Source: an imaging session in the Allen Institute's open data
# In deep visual cortex, the eye shifts which cells respond and running sets how strongly

At first sight, the deep excitatory neurons in this mouse's primary visual cortex disagree about running. Some respond many times more strongly when the animal runs, some hardly change, and a few respond less. It would be natural to call them different kinds of cell.

Much of the disagreement comes from the eye. This mouse tended to hold its eye in one position when it ran and in another when it rested, so the same picture fell on a different part of the retina. With the eye in the same place, all 58 cells that responded most dependably to the pictures were stronger during running, typically threefold. That amplification disappeared within a second of a stop, long before the pupil had shrunk. At rest the responses were erratic as well as weak, and cells that preferred the same picture rose and fell together.

## The circuit and the experiment

Primary visual cortex (V1) receives the retinal image through the thalamus. Each of its excitatory neurons responds to patterns in a limited patch of the visual field, its receptive field. Local inhibitory cells and long-range signals about movement and arousal regulate the size of that response, called its gain. The 120 excitatory cells recorded here lay in one plane 375 µm below the surface, probably in upper layer 5, a layer that sends V1's output to other cortical areas and to subcortical targets.

The mouse, a four-month-old male, had learned to lick for water when a repeatedly flashed photograph changed. It had seen these eight photographs in 11 earlier sessions. This was its first session of passive viewing, with the spout withdrawn and no reward. For an hour, pictures appeared for 250 ms every 750 ms. The picture changed 353 times, and 165 flashes were omitted. Five minutes of grey screen came before and after, followed by ten repeats of a short film.

The head was fixed, but the mouse could run on a disc. It did so in many short bouts, for about half of the hour. It also made about 730 saccades, or quick eye movements, during the session. Its eye moved mostly horizontally, and eye position is given here in lengths of a typical saccade.

The cells carried the calcium indicator GCaMP6f, which brightens when they fire. A "response" below is that brightening. It includes glow from surrounding axons and dendrites, known as neuropil, which supplies up to 60% of the average over all cells. "Events" are the discrete calcium rises, a stricter measure that misses weak firing.

Brightening began about 65 ms after picture onset. Most cells (109 of 120) distinguished among the pictures, but only about six produced an event on any one flash, and ten cells supplied 53% of all event activity. Fifty-eight selective cells, here called picture cells, fired mainly during the flash and did so on more than a tenth of the showings of their preferred picture. Another 15 fired mainly in the grey gaps. The remaining 47 were not simply blind, since 29 of them followed the film reliably.

## 1. Eye position shifts which cells a picture drives

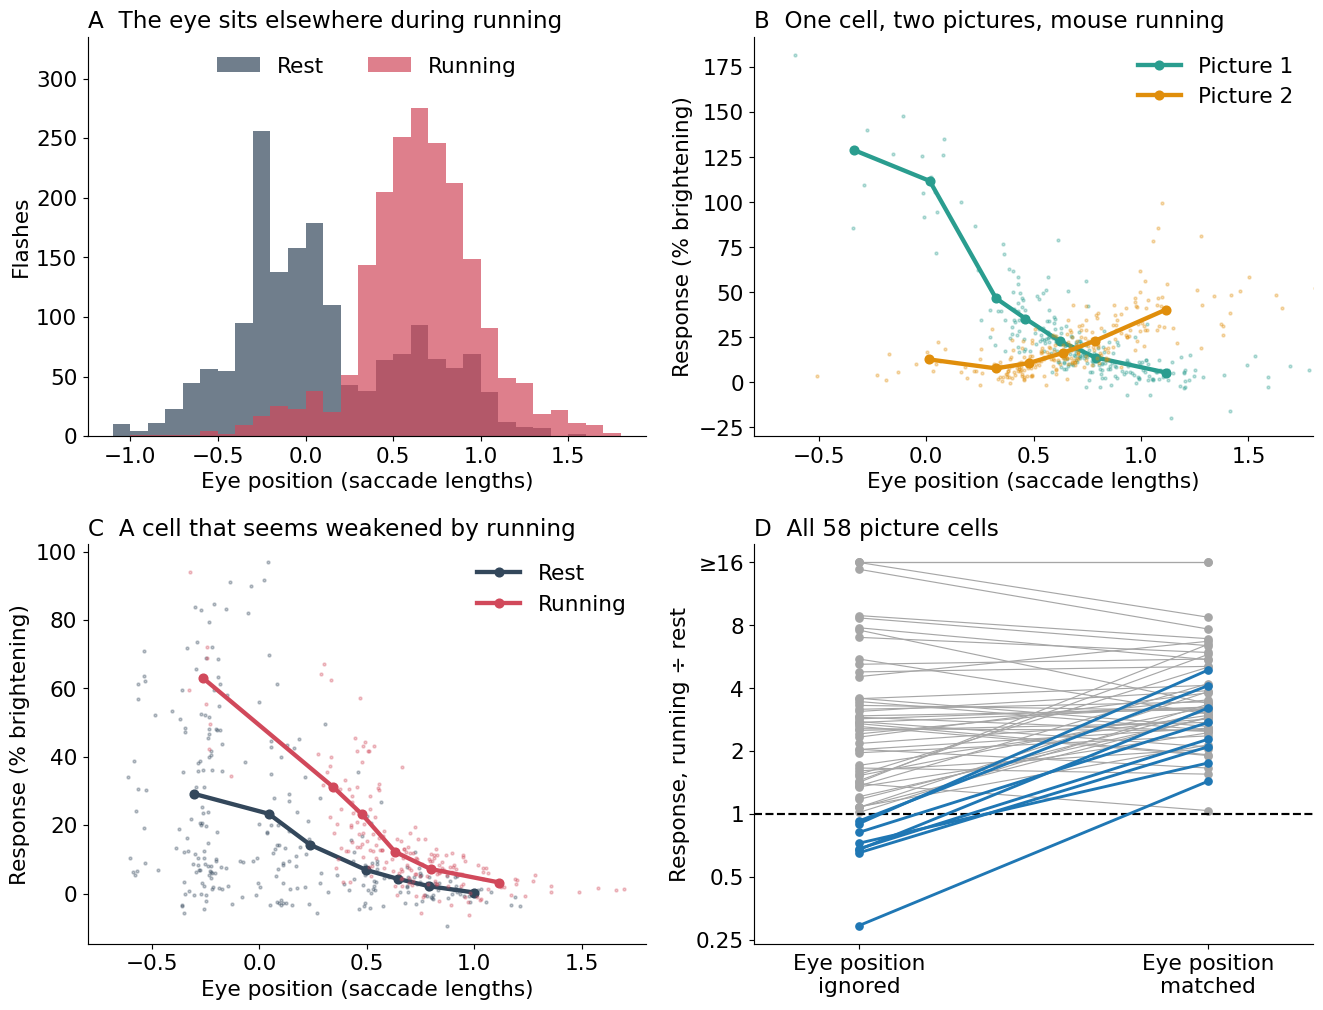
Even within running, 45 of the 58 picture cells changed their response with horizontal eye position, beyond what time-shifted comparisons produced. Eighteen favoured one direction and 27 the other. The effect was large: across less than one saccade length, the typical sensitive cell changed its response threefold. Even so, 36 of the 58 kept their preferred picture across that range. Eye position alone predicted 18% of the flash-to-flash variance of the median picture cell on held-out trials, and 86% in the best case. By comparison, only six cells tracked pupil size and seven tracked running speed.

The cells followed individual eye movements. When the eye shifted between two nearby flashes of the same picture, a sensitive cell's response moved in the expected direction 84% of the time. Slow drift cannot do that. The dependence also remained after allowing for brain motion, pupil size, speed and neuropil.

A cell could receive a signal about where the eye points, or it could simply see a different piece of the picture. The first account predicts one favoured eye position per cell, whatever is on the screen. Yet of 25 cells that were sensitive to eye position for two or more pictures, 15 favoured opposite directions for different pictures (panel B). The likely mechanism is therefore retinal: a small rotation of the eye slides an edge or a texture into or out of the receptive field.

## 2. With the eye in the same place, running amplifies nearly every picture cell

The population as a whole responded 2.4 times more strongly during running than at rest. But during running the eye typically sat two-thirds of a saccade length from its resting position (panel A above). Running thus changed both the state of the cortex and the image that reached it. The two can be separated because the eye often stayed put for the first few seconds of a pause.

Eight picture cells responded less during running, three of them significantly. All eight favoured the resting eye position. At matched eye positions all eight reversed, and responded 1.4 to 4.9 times more strongly during running (panel C and the blue lines in D). All 58 cells then lay on the side of amplification, 56 significantly. The median gain was 3.2, with the middle half of the cells between 2.5 and 4.7. Cells still differed in how much they gained, but hardly at all in direction.

The median gain stayed between about three and four when pupil size or time in the session was also matched, or when the neuropil was subtracted in full. In each case more than 90% of the cells remained amplified. Events gave the same picture, with 57 of 58 cells amplified. The rule was looser among the other 62 cells: at matched eye positions 41 had more event activity during running, and five had significantly less.

The extra activity carried information. A single flash could be identified among the eight pictures on 99% of held-out running trials and 83% of resting trials. From events alone the figures were 91% and 52%, against a chance level of 12.5%.

Better stimulus coding during running is well established (Christensen and Pillow, 2022, PMC8967903), and running is known to recruit several classes of inhibitory cell that could regulate gain (Pakan et al., 2016, PMC5030095). What this session adds is that an increase shared by nearly all picture cells can look like a mixture of enhancement and suppression. It does not show that running-suppressed cells in other recordings have the same explanation.

## 3. The gain falls as soon as the mouse stops

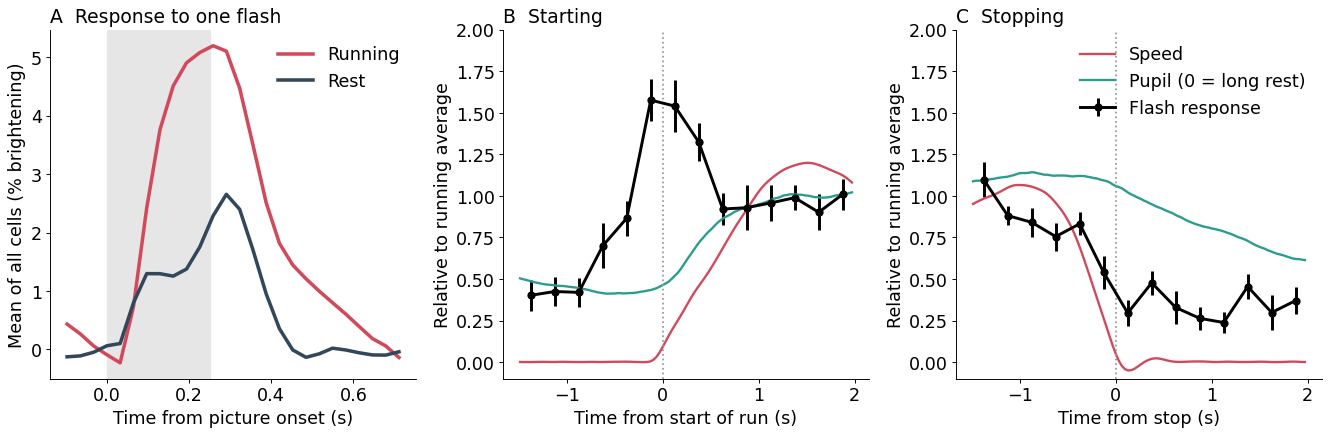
The amplifier behaved much like a switch. Slow, medium and fast running gave almost the same response, within 7% of the running average. In the first second after a stop, the response was already down to 37% of its running size. After more than 15 seconds of rest it was 39%. A brief pause therefore cost as much as a long rest, and allowing for eye position changed this little (34% and 27%).

The pupil, the usual index of arousal, was far slower (panel C). During that first second it still held three-quarters of its running dilation. Among resting flashes, pupil size was almost unrelated to the response (correlation −0.06).

Rest also changed the shape of the response (panel A). The first 100 ms was relatively preserved, at 64% of its running size. The response then stalled, reaching only 30% of the running value at about 200 ms, before rising to a late peak. The stall belonged mainly to the neuropil. The picture cells' own brightening merely slowed, and their events were scarce from the outset. One plausible reading is that the first volley of visual input arrives in both states, and that at rest inhibition holds back the firing it would otherwise cause.

The timing constrains the source of the gain. In other mice, cortical axons that release acetylcholine stay active throughout walking and then fade slowly along with the pupil. Axons that release noradrenaline quieten faster at a stop, but they are most active around the start and decline during the walk (Reimer et al., 2016, PMC5105162). The gain here was both sustained during running and quick to end, so neither time course alone fits it well. A fast input tied to movement, acting on the thalamus or on local inhibition, is a reasonable guess.

## 4. The cortex stirs just before a run, together with the eye

Across 162 starts, population activity began to rise about 0.2 s before the disc reached a slow walking speed. The pupil followed about a third of a second later. During flashes that coincided with a start, brightening exceeded 1.5 times the usual running response, and the overshoot was gone within about half a second (panel B above).

This lead need not mean that V1 plans the run. A saccade preceded about half of the starts, typically by 0.19 s, whereas the same short interval contained a saccade at only 3.5% of random resting moments. The brain also began to jiggle slightly at that time, so the body was already moving. On the grey screen, activity rose with the start of running and not ahead of it.

The burst was larger when the eye moved. The population brightened by 6.1% at starts with a saccade and by 3.6% at starts without one, over and above the average flash response. Forty-five saccades made at rest, with no run following, brightened it by 5.6%, about as much as a picture does during running. But these too came with brain jiggle and a widening pupil, and saccades in mid-run gave only 1.3%, so the eye movement may largely mark a moment of arousal. Much of the burst was shared with the neuropil, but it also appeared in the cells' own events.

Mouse V1 is known to receive a non-visual saccade signal from the pulvinar, a higher-order thalamic nucleus (Miura and Scanziani, 2022, PMC9534749). Such an input could contribute here, together with the sweep of the screen across the retina. The early activity is best read as part of a coordinated start involving eye, body and cortical gain.

## 5. Cells fluctuate together for different reasons in the two states

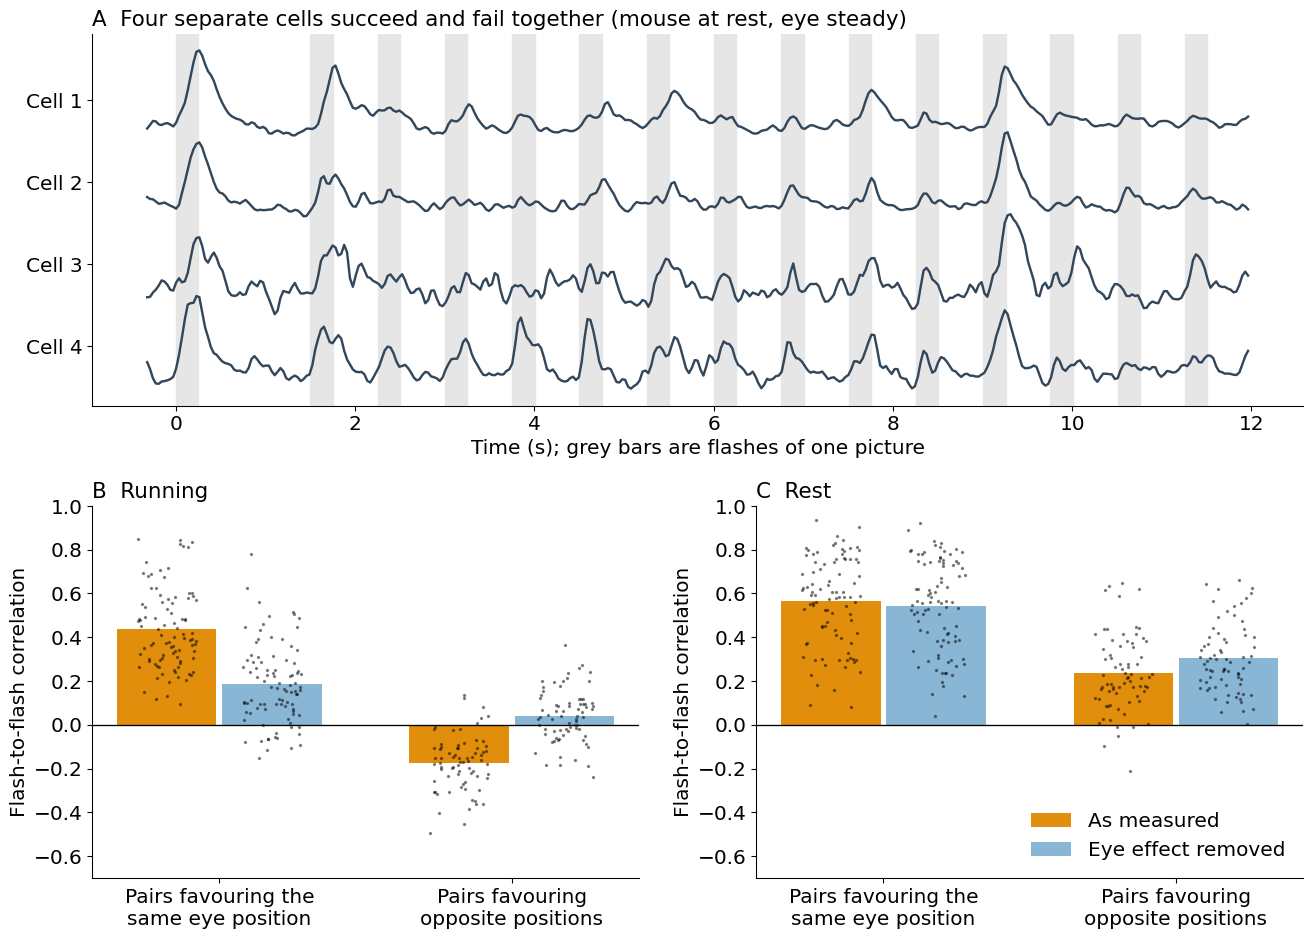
Cells that prefer the same picture tend to respond strongly on the same flashes. Across 224 such pairs, this correlation averaged 0.15 during running and 0.41 at rest, compared with 0.01 for mismatched flashes.

During running, the eye created what looked like competing teams (panel B). Pairs that favoured the same eye position correlated at +0.44, and pairs that favoured opposite positions at −0.17. Removing the effect of eye position reduced these values to +0.18 and +0.04. The apparent rivalry needed no inhibition between the teams. The picture was probably moving from one set of receptive fields to another.

At rest, eye position explained almost none of the coupling (panel C). Even the opposing teams seemed to rise and fall together, but that was mostly shared neuropil. With it subtracted they correlated at only 0.03, while teammates stayed near 0.4.

The resting response was small, yet it varied from flash to flash at least as widely as the running one. It fell below a quarter of the running average on 48% of repeated flashes, against 4% during running, and exceeded that average on 12%. These were the two ends of a continuum, and even the weak responses still identified the picture 68% of the time. The resting circuit could respond in full, but did so only now and then.

Four widely separated cells that preferred the same picture were the extreme case of coupling (panel A). They correlated at 0.82 during rest, and at 0.79 with the neuropil fully subtracted. During running they remained correlated at 0.38 even after allowing for the eye, which suggests shared input or connections among them. On the grey screen they were nearly silent. Neuropil mattered more for the average pair: subtracting it lowered the correlations to 0.09 during running and 0.27 at rest, leaving the difference between states intact.

Strong resting responses tended to be followed by a widening of the pupil over the next second (correlation 0.34, against at most 0.09 for time-shifted comparisons), even when no run or saccade followed. Brief arousals probably raise the gain for a flash or two, and the sluggish pupil reports them afterwards. Fidgets that did not turn the disc may accompany these moments.

## 6. Picture cells adapt in one flash, while gap cells keep going

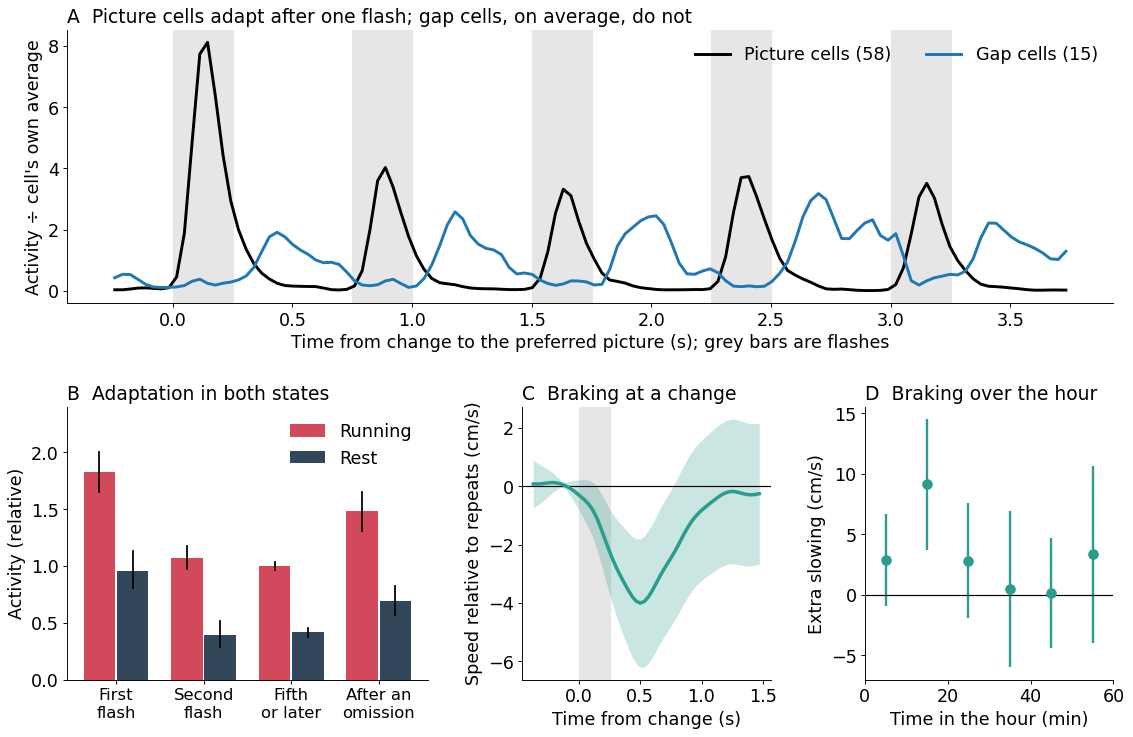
The first flash of a new picture evoked 1.9 times the event activity of the fifth and later flashes. By the second flash the ratio was down to 1.06. Fifty-four of the 58 picture cells showed this drop, and the population showed it in both states (panels A and B). State mattered as much as a change did: a new picture at rest evoked about the same activity as a much-repeated picture during running.

Recovery was fast too. One omitted flash lengthened the gap from 0.5 to 1.25 s, and the same picture then evoked 1.6 times its adapted activity. That is about two-thirds of the boost given by a change. During the omission itself, events increased in only about four cells and not in the population. This agrees with work in the upper layers, where excitatory cells are mostly quiet during omissions while one class of inhibitory cell, the VIP cell, ramps up (Garrett et al., 2020, PMC7043888).

A picture-specific fatigue that recovers over a second or so, such as depression of the active synapses, could explain much of the change response without any prediction. A contribution from the VIP ramp to the recovery cannot be excluded.

The 15 gap cells behaved differently. They typically peaked about 0.2 s after the picture vanished, and they were selective for which picture had just gone. Fourteen preferred one of just three pictures. As a group they did not adapt: six were more active after the first flash than after late repeats, and nine were less active. They may be responding to the reverse contrast step when the picture gives way to grey, or rebounding from inhibition. Either way, they leave a weak trace of the picture in the gap. Population events in the gap identified the preceding picture 28% of the time, about twice chance.

## 7. The change signal lasts through an hour without reward

Although no water was available, the mouse still reacted to changes. When running, it slowed by 3.5 cm/s more after a change than after a repeat (95% interval 1.4 to 5.5; panel C above). This may be a remnant of stopping to lick. Braking was strongest between the tenth and twentieth minutes and weak both before and after, with no reliable trend across the hour (panel D).

The cells' preference for changes was steady, as expected if it arises from adaptation. During running, a change evoked 1.80 times the event activity of a repeat in the first 20 minutes and 1.79 times in the last 40. A larger cortical response did not predict harder braking on a given trial (correlation 0.07).

The average response did fall by 39% between the first and last 20 minutes, but the mouse also went from running 74% of the time to 37%. Within running the fall was only 15%, and events rose by 13%. There is thus no consistent sign of a general fatigue. Individual cells did drift: at matched eye position during running, 24 strengthened and seven weakened. Those changes partly tracked the cells' baseline brightness, so a slow shift of focus is as plausible a cause as plasticity.

## What this session shows

In this patch of cortex, three influences shaped the response to a familiar picture, each by a factor of two to three. Eye position shifted which cells received suitable input. The preceding second determined how adapted that input was. Movement set a common gain that was high and steady during running, and low and flickering at rest.

These are observations from one plane in one mouse on one day. Receptive fields, inhibitory cells and thalamic inputs were not measured, so the mechanisms remain inferences. Calcium signals also exaggerate differences in firing, so a threefold gain in brightness need not be a threefold gain in spikes. The direction and timing of the effects are on firmer ground than their exact size.

